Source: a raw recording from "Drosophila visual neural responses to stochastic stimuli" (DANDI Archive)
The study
The authors change ion channel or receptor expression in single cell types of the fruit fly's motion-detection circuit, to ask how the timing of excitatory and inhibitory inputs relates to the speed tuning of the direction-selective T4 and T5 cells. Mi1 is an excitatory medulla input to T4.

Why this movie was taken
It is one of many recordings of Mi1 responses in control and manipulated flies, and was not chosen for what it shows. A living female Drosophila expresses GCaMP6f (brighter when calcium rises) in Mi1, with RNAi against a nicotinic acetylcholine receptor in Mi1. Two-photon imaging of the optic lobe, 930 nm excitation; one greyscale fluorescence panel. The session used visual stimuli, but what was shown in this clip, and when, is not stored. Horizontal stripes or uniform flicker are probably stray stimulus light. The clip is an excerpt, 0 to 59.69 s, 195 frames about 0.31 s apart, each an average of 4 raw frames (stated rate 13 Hz; a series header says 3 Hz, taken as an error), so fast changes are blurred. Frames appear already motion-corrected (black margins and jumps possible); slight smoothing, fixed contrast, no bleaching correction. Scale not recorded; orientation may be rotated or mirrored.

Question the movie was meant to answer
How does calcium in Mi1 neurons vary over time during visual stimulation when this receptor is targeted by RNAi, and does it differ between parts of the field?

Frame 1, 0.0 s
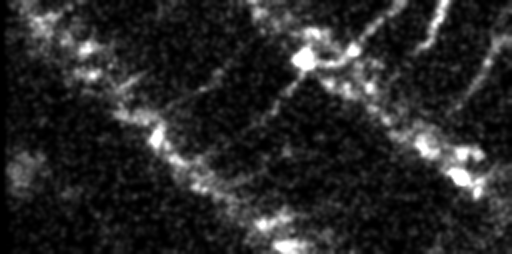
Mi1 neurons carry light-increment (ON) signals through the columns of the fly's medulla, each sending an axon across its layers. From other work, L1 releases less glutamate when light brightens, which lifts inhibition through chloride channels (GluClα), while GABA receptors (Rdl) shape the same response (PMC6845231). Mi1 then depolarises, calcium enters, and its cholinergic terminals excite T4. Mi1 arbours lie in M1, M5 and M9/10 (PMC5991427). The RNAi targets a nicotinic receptor in Mi1, so it may weaken cholinergic input; knockdown strength cannot be seen here.

Two beaded bands of GCaMP6f signal, linked by thin neurites, fit two of these layers. A hazy round body beyond one band is probably a Mi1 cell body. Medulla cell bodies lie in the cortex outside the layers (PMC5991427), so that band is probably distal (M1) and the other deeper (probably M5). The fibres leaving the deeper band are then probably axons running on toward M9/10, outside the field.

The varicosities are unequally bright: a large swelling where a neurite joins the deeper band is saturated. One frame cannot separate calcium from expression or thickness, so this is a baseline taken mid-recording.

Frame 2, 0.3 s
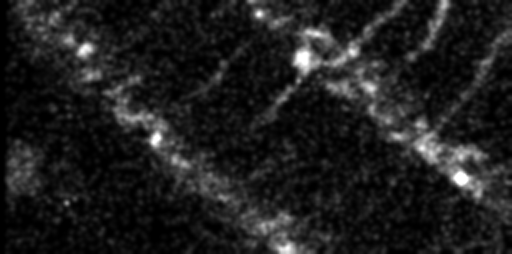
Mi1 neurons probably lost calcium together within this 0.3 s step. Fluorescence falls by about a quarter in the deeper band and a third in the distal one, and the probable cell body and the axons leaving the deeper band dim as well. A fall shared by cell body, axons and both arbours fits calcium declining through whole cells, as L1's inhibition returns or an earlier ON response adapts. GCaMP6f can follow such a step, since its half-decay is about 0.3 s at 20 °C in vitro (PMC5138832).

The brain hardly moved in plane. The thin neurites look broken differently from the previous frame, but they are so dim that photon noise alone would do this, so they give no evidence of a different slice.

The fall is uneven: the large swelling and one bouton farther along the deeper band stay saturated, so their cells probably began with more calcium or hold more indicator. Saturation may also hide an early loss there.

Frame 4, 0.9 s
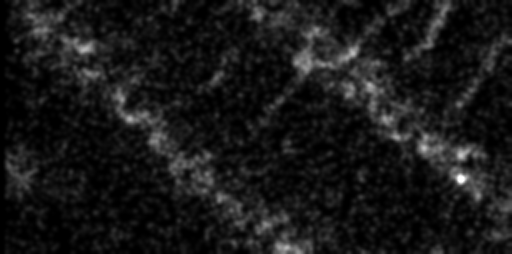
Calcium keeps falling in most of these Mi1 neurons. The large swelling, saturated until now, drops to less than half its signal over about 0.6 s, and both bands lose about a quarter to a third while keeping their form. The probable cell body dims too, which favours a calcium fall through whole cells. The pace is slightly slower than GCaMP6f's own decay, so some calcium entry may have continued. If the stimulus has darkened or an ON response is settling, L1's glutamate would pull Mi1 back toward rest and reduce its drive to T4, but this is a guess without stimulus timing.

The fall is uneven: one bouton farther along the deeper band stays bright, losing only about a quarter of its signal, so its cell may hold more calcium or more indicator. Nothing here isolates an effect of the receptor RNAi.

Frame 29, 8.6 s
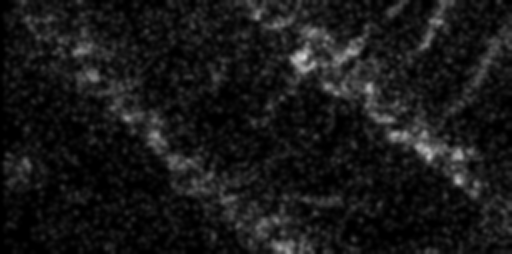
Mi1 calcium sinks, stays low for several seconds and then partly recovers. Both bands are lowest at about 6.2 s, rise abruptly by 6.8 to 7.1 s, dip and peak again at 8.3 s. The large swelling is then about twice its low level and has begun to fall by 8.6 s. Stray light in the dark tissue dims at 6.5 s and brightens at 6.8 s, so the first rise may be an ON response as L1's inhibition eases. GCaMP6f decay is too quick to explain seconds of dimness, so calcium itself probably stayed low.

The axons leaving the deeper band dim and recover with the arbours, as expected if calcium changes throughout the cells, and the arbours keep their form.

Recovery is uneven. The distal band stays weaker, and the once-brightest bouton, which also rose alone at 5.2 to 5.5 s, has fallen by 8.6 s while the swelling remains higher. Neighbouring columns may be seeing different light. Without a control, none of this can be assigned to the receptor RNAi.

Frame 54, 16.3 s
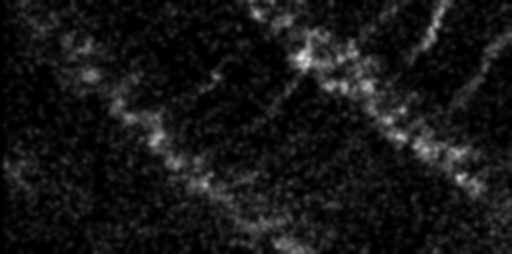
Mi1 neurons fire a series of brief calcium rises here, separated by returns to a low level. After a dip at 9.5 to 10.2 s, the swelling, several distal varicosities and the hooked neurite flash at 11.7 s and are down again one frame later. The strongest event comes at 14.8 s: both bands rise by more than half over about 0.6 s, the swelling nearly saturates, and boutons farther along the deeper band lead it by one frame. By 15.1 s much of the rise is gone. A second rise peaks at 16.0 s, favouring mid-band boutons, and is already falling at 16.3 s.

Stray light is bright at 14.5 s and falls to its lowest by 15.1 s, so the large rise probably follows a brightening that eased L1's inhibition, and its quick loss a darkening. Falls of this speed are close to what GCaMP6f decay allows.

The axons leaving the deeper band rise with the arbours, consistent with calcium filling whole cells. Columns led in turn at 14.5 and 16.0 s, perhaps because each sees a different patch of light. No effect of the receptor RNAi can be isolated.

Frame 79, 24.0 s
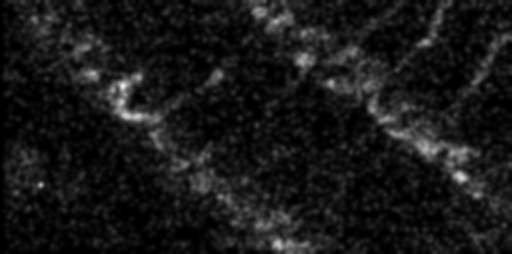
Mi1 calcium dips to a low near 20.3 s and then climbs for about two seconds, with neighbouring columns peaking at different moments. At 21.5 s two clusters facing each other across the gap brighten together, and at 22.2 s the hooked neurite of the distal band, the gap neurite leading from it and the cluster where that neurite meets the deeper band all peak. These three parts probably belong to one Mi1 cell whose arbours in both layers fill with calcium together. The swelling peaks at 22.2 s as well.

The distal band gains relatively more than usual. Stray light hardly changes, so a local or moving stimulus that reached columns in turn is a better guess than a full-field brightening, though L1's inhibition could ease in either case.

The rise fades by about 23.4 to 23.7 s. The hook recovers some brightness at 24.0 s, while the swelling ends dimmer than at 16.3 s. The gap neurite looked more continuous when its arbours were brightest, which fits calcium in that cell. The receptor RNAi's effect is untestable here.

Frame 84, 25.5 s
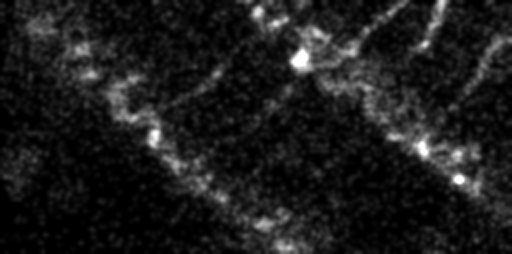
Many Mi1 neurons have a fast calcium rise that probably answers a brightening. A small rise at 24.3 s decays over about a second. Stray light in the dark tissue then dips at 24.9 s and jumps up at 25.2 s while Mi1 is still low. In the next frame the large swelling saturates, two boutons farther along the deeper band brighten strongly, and the bouton beside the hook in the distal band more than doubles. A response within one 0.3 s frame of the light is what Mi1 should do as L1's glutamatergic inhibition eases.

The hook weakens before the event and then recovers only partly, while the middle of the deeper band hardly changes. The rise is therefore not a uniform gain change; those columns may have received less light or respond less.

The axons leaving the deeper band brighten in the same frame, consistent with depolarisation and calcium entry throughout the cells. One onset cannot reveal whether the receptor RNAi altered its size or timing.

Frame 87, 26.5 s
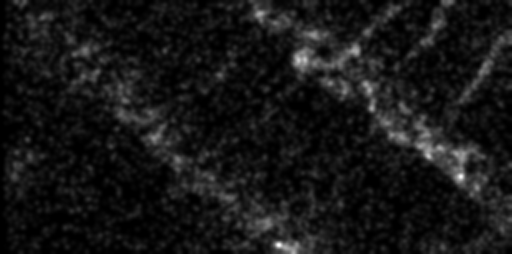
Mi1 neurons lose most of their brief calcium rise within about a second. The large swelling falls from saturation and by 26.5 s is only a little above its level before the event, while the two boutons farther along the deeper band drop most in the first 0.3 s. That first step is close to GCaMP6f's own decay once calcium entry slows; the later part is slower, so some entry probably continues in the swelling's cell. In other work, Mi1 peaks after a light step and relaxes to a plateau within 2 s (PMC6845231), so the decline needs no darkening, although renewed glutamate release from L1 would also lower calcium.

The middle of the deeper band, which gained little, changes little, whereas the distal band falls back to a dim level. The bright speck near one end of the distal band at 26.5 s is within noise, since that varicosity as a whole does not gain. The brain stays in place, so the decline is not a shift. It cannot be attributed to receptor RNAi without controls.

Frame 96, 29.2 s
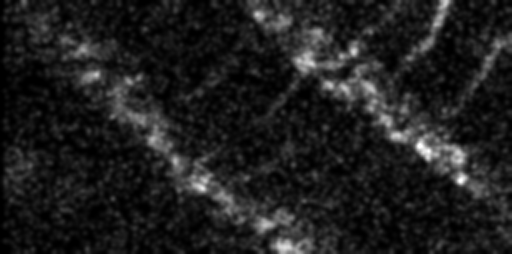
Mi1 calcium sinks to a low at 27.7 s and then rises twice, each time as the light brightens, but in different columns. Stray light is brighter at 28.0 to 28.3 s, and by 28.3 to 28.6 s the large swelling and one bouton group farther along the deeper band rise strongly, the swelling back to near saturation. The light drops at 28.6 s and calcium falls at 28.9 s. The light is bright again at 28.9 to 29.2 s, and at 29.2 s mid-band boutons of the deeper layer gain together with a cluster facing them in the distal band, while the swelling stays moderate.

Both rises fit release from L1 inhibition. Facing clusters that brighten together probably belong to the same column, so the unevenness looks like a difference between columns more than between layers. It also shows that the middle cells can respond and were not simply poor in indicator.

One axon leaving the deeper band also brightens with the second rise, consistent with calcium filling whole cells. The size of either rise cannot be assigned to receptor RNAi, since stimulus strength is unknown.

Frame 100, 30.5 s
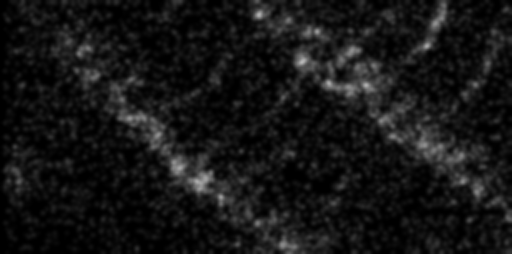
Mi1 calcium reaches a field-wide peak at 29.5 s, one frame after the stray light was brightest, and then falls. At 29.5 s the large swelling nearly saturates, mid-band boutons of the deeper band join it, and the distal band is bright too. By 29.8 s much of this is lost, consistent with GCaMP6f decay after calcium entry slows. The ON response may be adapting, or L1's inhibition returning.

The decline then differs between columns. Boutons farther along the deeper band fade steadily to a haze by 30.5 s. Mid-band boutons of the deeper band and the cluster facing them in the distal band brighten again at 30.2 s, and one axon leaving the deeper band brightens with them. This pairing across layers suggests one or a few Mi1 cells received a later input that their neighbours did not.

The swelling's rapid return shows that its column was not finished when the mid-band columns began, so the columns overlap in time. No RNAi effect can be isolated.

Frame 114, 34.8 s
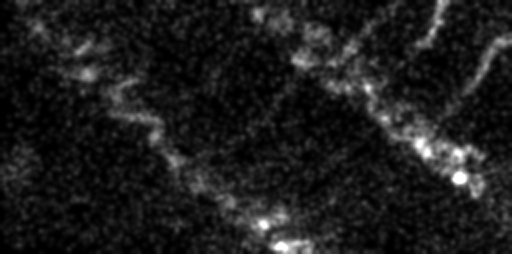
Mi1 neurons toward one end of the sampled columns have a fast calcium rise. Both layers are modest from 31 to 34 s, with a partial recovery around 32 s when the swelling and the bouton beside the hook brighten together, and a brief rise in the outermost end varicosity of the distal band at 32.9 s. After a low at 34.2 s, the two end varicosities of the distal band begin to rise at 34.5 s with one deeper bouton. By 34.8 s the boutons farther along the deeper band brighten sharply, one to saturation.

The large swelling does not gain, though it led with these boutons at 25.5 s. Because medulla columns map visual space and these sites lie at the same end in both layers, the neighbouring columns may have seen a local brightening that eased their L1 inhibition, while the swelling's column did not. Stray light is slightly raised at 34.5 to 34.8 s, so the light changed at about this time.

An axon leaving the deeper band brightens too. The arbours keep their form, so refocusing is not needed to explain the rise. The RNAi's contribution remains unknown.

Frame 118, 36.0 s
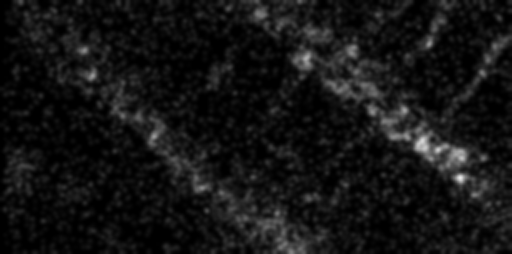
The Mi1 neurons toward one end of the sampled columns return most of the way to baseline within about a second, so their calcium rise was a transient. The saturated bouton in the deeper band stays bright at 35.1 s, then dims, remaining visible at 36.0 s. In the distal band, the outermost varicosity follows a similar course into haze, while the one beside it falls within the first two steps.

A similar decline in two layers fits calcium clearing from cells that span both. It is slower than GCaMP6f's half-decay of about 0.3 s, so calcium itself probably lingered, with either an adapting ON response or renewed L1 inhibition behind its fall. The large swelling holds its modest level throughout, which supports the earlier reading that its column did not share this event.

The axons leaving the deeper band fade with these arbours. Whether the receptor RNAi shaped this decay cannot be judged without a control.

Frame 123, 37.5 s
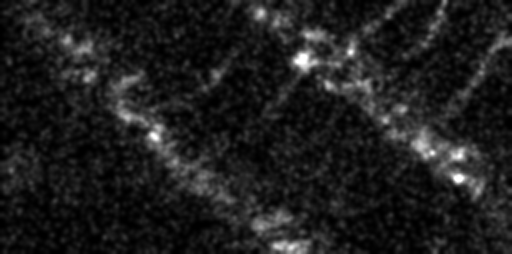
Mi1 neurons have two calcium rises about a second apart. At 36.6 s varicosities in both layers brighten, including the large swelling and the boutons farther along the deeper band, one frame after stray light rose. They sink by 37.2 s. At 37.5 s the swelling reaches saturation with one of those boutons, and the bouton beside the hook in the distal band flares, as the stray light brightens again.

Across the bands the two rises are about equally large so far. The second differs by being concentrated in the swelling and in the bouton beside the hook, two sites that also rose together at 25.5 s. They may belong to one column or share input. Release from L1 inhibition could produce both rises, and the swelling has rejoined sites it did not follow at 34.8 s, so its column remains responsive.

The middle of the deeper band and the axons leaving it are dimmer at 37.5 s than at the first peak while the swelling is brighter, which again points to differences between cells. The size of the rises cannot be tied to the receptor RNAi.

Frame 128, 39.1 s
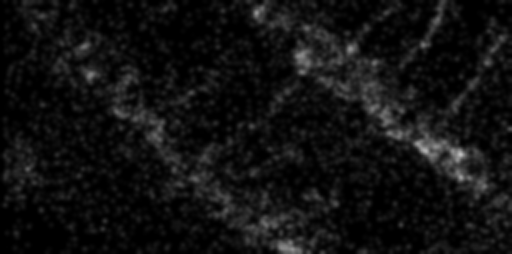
Mi1 calcium peaks across both layers at 37.8 s, one frame after the stray light was brightest, then falls in a fast step followed by a slower decline. At the peak the rise has spread: mid-band varicosities of the deeper band, the hook and several varicosities in the distal band brighten, while the large swelling stays near saturation and the bouton beside the hook is already fading. One frame later most sites drop, the swelling included, consistent with GCaMP6f decay once calcium entry falls.

Calcium then lingers above its low level until 38.8 s and drops again at 39.1 s, when the stray light has dimmed, as expected if a darkening restores L1's inhibition. One bouton farther along the deeper band is still distinct at 38.8 s and merges into haze by 39.1 s, so entry there may have outlasted that at the swelling.

The axons leaving the deeper band also peak at 37.8 s, consistent with calcium filling whole cells. Whether the receptor RNAi shaped this two-phase decline cannot be told without controls.

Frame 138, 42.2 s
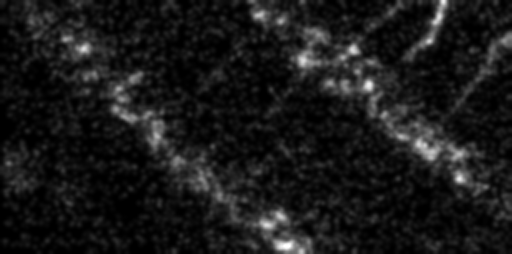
Mi1 calcium bottoms out and then rebuilds in steps over a little more than a second. Both layers are low from 39.4 to 40.9 s. At 41.2 s both bands rise by about a third or more within one frame, including the large swelling, and climb slowly from there to 42.2 s. A gradual easing of L1 inhibition, or recovery from adaptation, could produce this rise. Stray light hardly changes, so a full-field brightening is not evident.

The gain is uneven. Mid-band boutons of the deeper layer strengthen with one axon leaving that layer, while the large swelling stays moderate. By 41.8 to 42.2 s the end varicosities of the distal band are bright, but the deeper boutons that rose with them at 34.8 s gain only modestly, so this pairing across layers is not fixed.

The brightening axon probably belongs to the cells whose mid-band boutons strengthen, which favours a cell-wide calcium rise over refocusing. The receptor RNAi's effect on this recovery cannot be judged.

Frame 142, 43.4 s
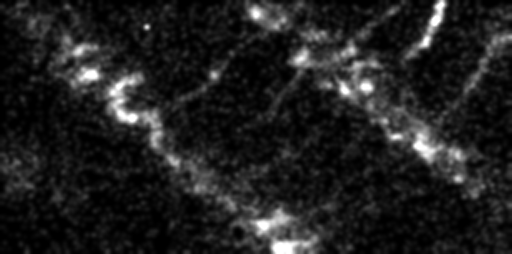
Mi1 calcium dips for one frame and then climbs over about a second to a strong field-wide peak, with the distal band gaining most at the end. At 42.8 to 43.1 s mid-band boutons of the deeper band brighten to saturation together with an axon leaving that band, and boutons farther along are bright as well. The hook, two boutons beyond it and the end varicosities of the distal band keep rising to 43.4 s, some to saturation. The large swelling reaches only a moderate level. Columns released from L1 inhibition at different moments, or for different lengths of time, could produce this order.

Stray light hardly changes, so the drive was probably local or moving and not a full-field flash.

The gap neurite leading from the hook becomes continuous as the hook peaks, as it did near 22 s, and the cluster it reaches in the deeper band is bright too. This fits calcium rising through one Mi1 cell that spans both layers; the arbours keep their form, so a change of plane is not needed. Dependence on the receptor RNAi remains unknown.

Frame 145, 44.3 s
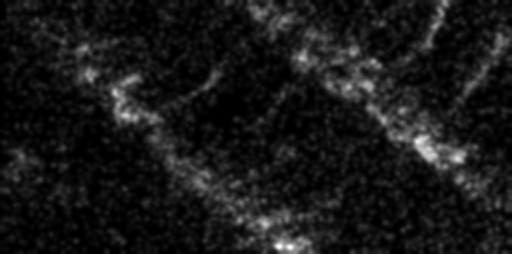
Calcium falls quickly in these Mi1 neurons, most in the distal band, then more slowly. The hook and the two boutons beyond it lose a quarter to a half of their signal by 43.7 s, and the hook keeps its outline at a lower level through 44.3 s. The first step fits GCaMP6f decaying once calcium entry slows, through an adapting ON response or returning L1 inhibition, and would reduce Mi1 drive to T4. Since both bands still exceed their usual level at 44.3 s, some calcium entry probably continued.

The axon that rose with the mid-band boutons of the deeper layer fades with them and less abruptly than the hook, so its cells probably follow their own time course.

The outermost end varicosity of the distal band fades more slowly, and boutons farther along the deeper band dip but remain its brightest sites, so calcium entry may have lasted longer in those columns. The receptor RNAi's contribution cannot be judged.

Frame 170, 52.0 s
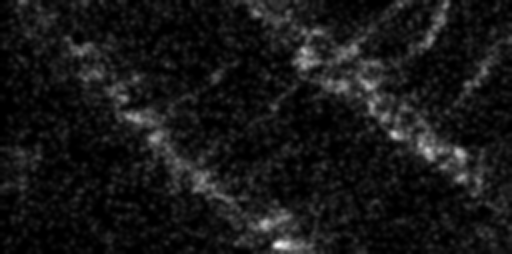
Mi1 calcium is modest for most of this interval, with two rises that favour different columns. At 45.2 s, just after the stray light rose, the swelling, boutons farther along the deeper band and several distal varicosities brighten together, and most settle within a second. Mid-band boutons of the deeper band then build up from about 47.1 s and peak at 48.0 to 48.3 s, while the distal band gains less. They fade by 48.9 s, and both layers are lowest near 50.2 s. Brief release from L1 inhibition in those columns could produce this.

One axon leaving the deeper band rises with the mid-band boutons while the farther axon changes little. It meets the band there, so calcium probably rose throughout one or a few cells.

The end varicosities of the distal band follow another course: bright at 45.5 s, bright again at 49.2 s, low at 50.2 s and rising once more by 52.0 s, when deeper boutons recover only moderately. No RNAi effect can be isolated.

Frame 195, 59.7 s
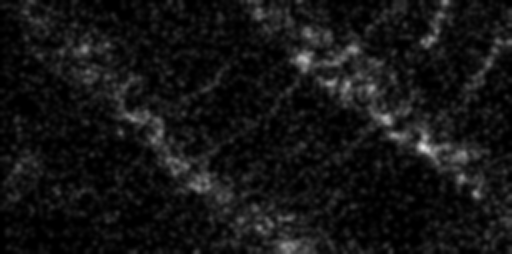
Mi1 neurons still produce band-wide calcium surges. At 52.6 s both bands rise sharply within one frame: the swelling, mid-band boutons of the deeper layer and varicosities along the distal band brighten together, the end varicosity to saturation. Most of this is lost within about 0.6 s, as expected from GCaMP6f decay after a brief ON response. A second surge at 54.8 s favours the swelling and one bouton near the far end of the deeper band.

That bouton then flickers, dim at 55.4 s, bright at 56.0 and 56.6 s, dim at 57.2 s, bright at 58.5 s and lost by 59.7 s. Both bands dip at 55.4, 57.2 and 59.1 s, when stray light is also low, so returning L1 inhibition at darkenings probably contributes.

The outermost end varicosity of the distal band fades from its 52.6 s peak and recovers little. The lowest levels of the bands do not decline over time, so bleaching is unlikely to explain weaker responses here.

The crossing neurite runs from the large swelling to a mid-band cluster in the distal layer, probably linking two arbours of one Mi1 cell. The receptor RNAi's effect remains untestable without controls.

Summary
Mi1 neurons carry ON signals through medulla columns to T4. From other work, brightening eases inhibition through GluClα, with Rdl also contributing (PMC6845231), so Mi1 depolarises, calcium enters and acetylcholine is released. Two bands of GCaMP6f-filled varicosities are probably two Mi1 layers. Round bodies beyond one band are probably cell bodies, which makes that band distal (M1) and the other deeper (probably M5), with axons running on toward M9/10.

Calcium fluctuated throughout. It began high at 0.0 s and fell over about a second. Brief field-wide rises peaked at 14.8, 25.5, 28.6, 29.5, 37.8 and 52.6 s, each losing much of its size within about a second. Slower rises peaked at 22.2 and 43.4 s, when the distal band gained relatively most, and a rise at 34.8 s was confined to one end. Axons and, at the start, a probable cell body changed with the arbours, as whole-cell calcium would. The arbours kept their form, so drift or refocusing explains little of this; small depth shifts cannot be excluded.

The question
The movie largely answers this. Calcium varied strongly over time, with rises within one 0.3 s frame (25.5 s), falls within about a second (25.5 to 26.5 s) and slower climbs (20.3 to 22.2 s, 42.5 to 43.4 s). Stray stimulus light gives a partial clock: band fluorescence tends to follow it by one frame, about 0.3 s, with a moderate correlation (about 0.5), as ON cells should. Calcium also differed between parts of the field. At 34.8 s varicosities toward one end rose in both layers while the large swelling did not, and at 48.0 s mid-band boutons of the deeper layer and one axon rose most.

The RNAi's effect stays unknown. A control fly of the same dataset follows stray light with a similar lag, so the ON response is present here, but stimuli are not matched and knockdown was not measured.

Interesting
1. Unevenness follows columns more than layers. The hook, its gap neurite and the cluster it reaches in the other layer shared fluctuations beyond the field-wide signal, as did two facing mid-band clusters. Whole Mi1 cells probably rise together, each driven by its own patch of space. Confidence is moderate. Labelling single Mi1 cells and flashing local spots would test it.

2. Some rises followed stray-light brightening (25.5, 29.5, 37.8 s), while those at 22.2 and 43.4 s came without a clear change in it and reached columns in turn. A local or moving stimulus could drive these; slow network input is an alternative. Confidence is moderate to low. Recording the stimulus with the calcium signal would decide.

3. Falls have a fast first step and sometimes a slower tail (37.8 to 39.1 s). The first is near GCaMP6f's own decay; the tail may be the plateau known in Mi1, which other work links to GABA receptors (PMC6845231). Confidence is low. Repeated light steps in control and knockdown flies would show whether this nicotinic receptor shapes the tail.

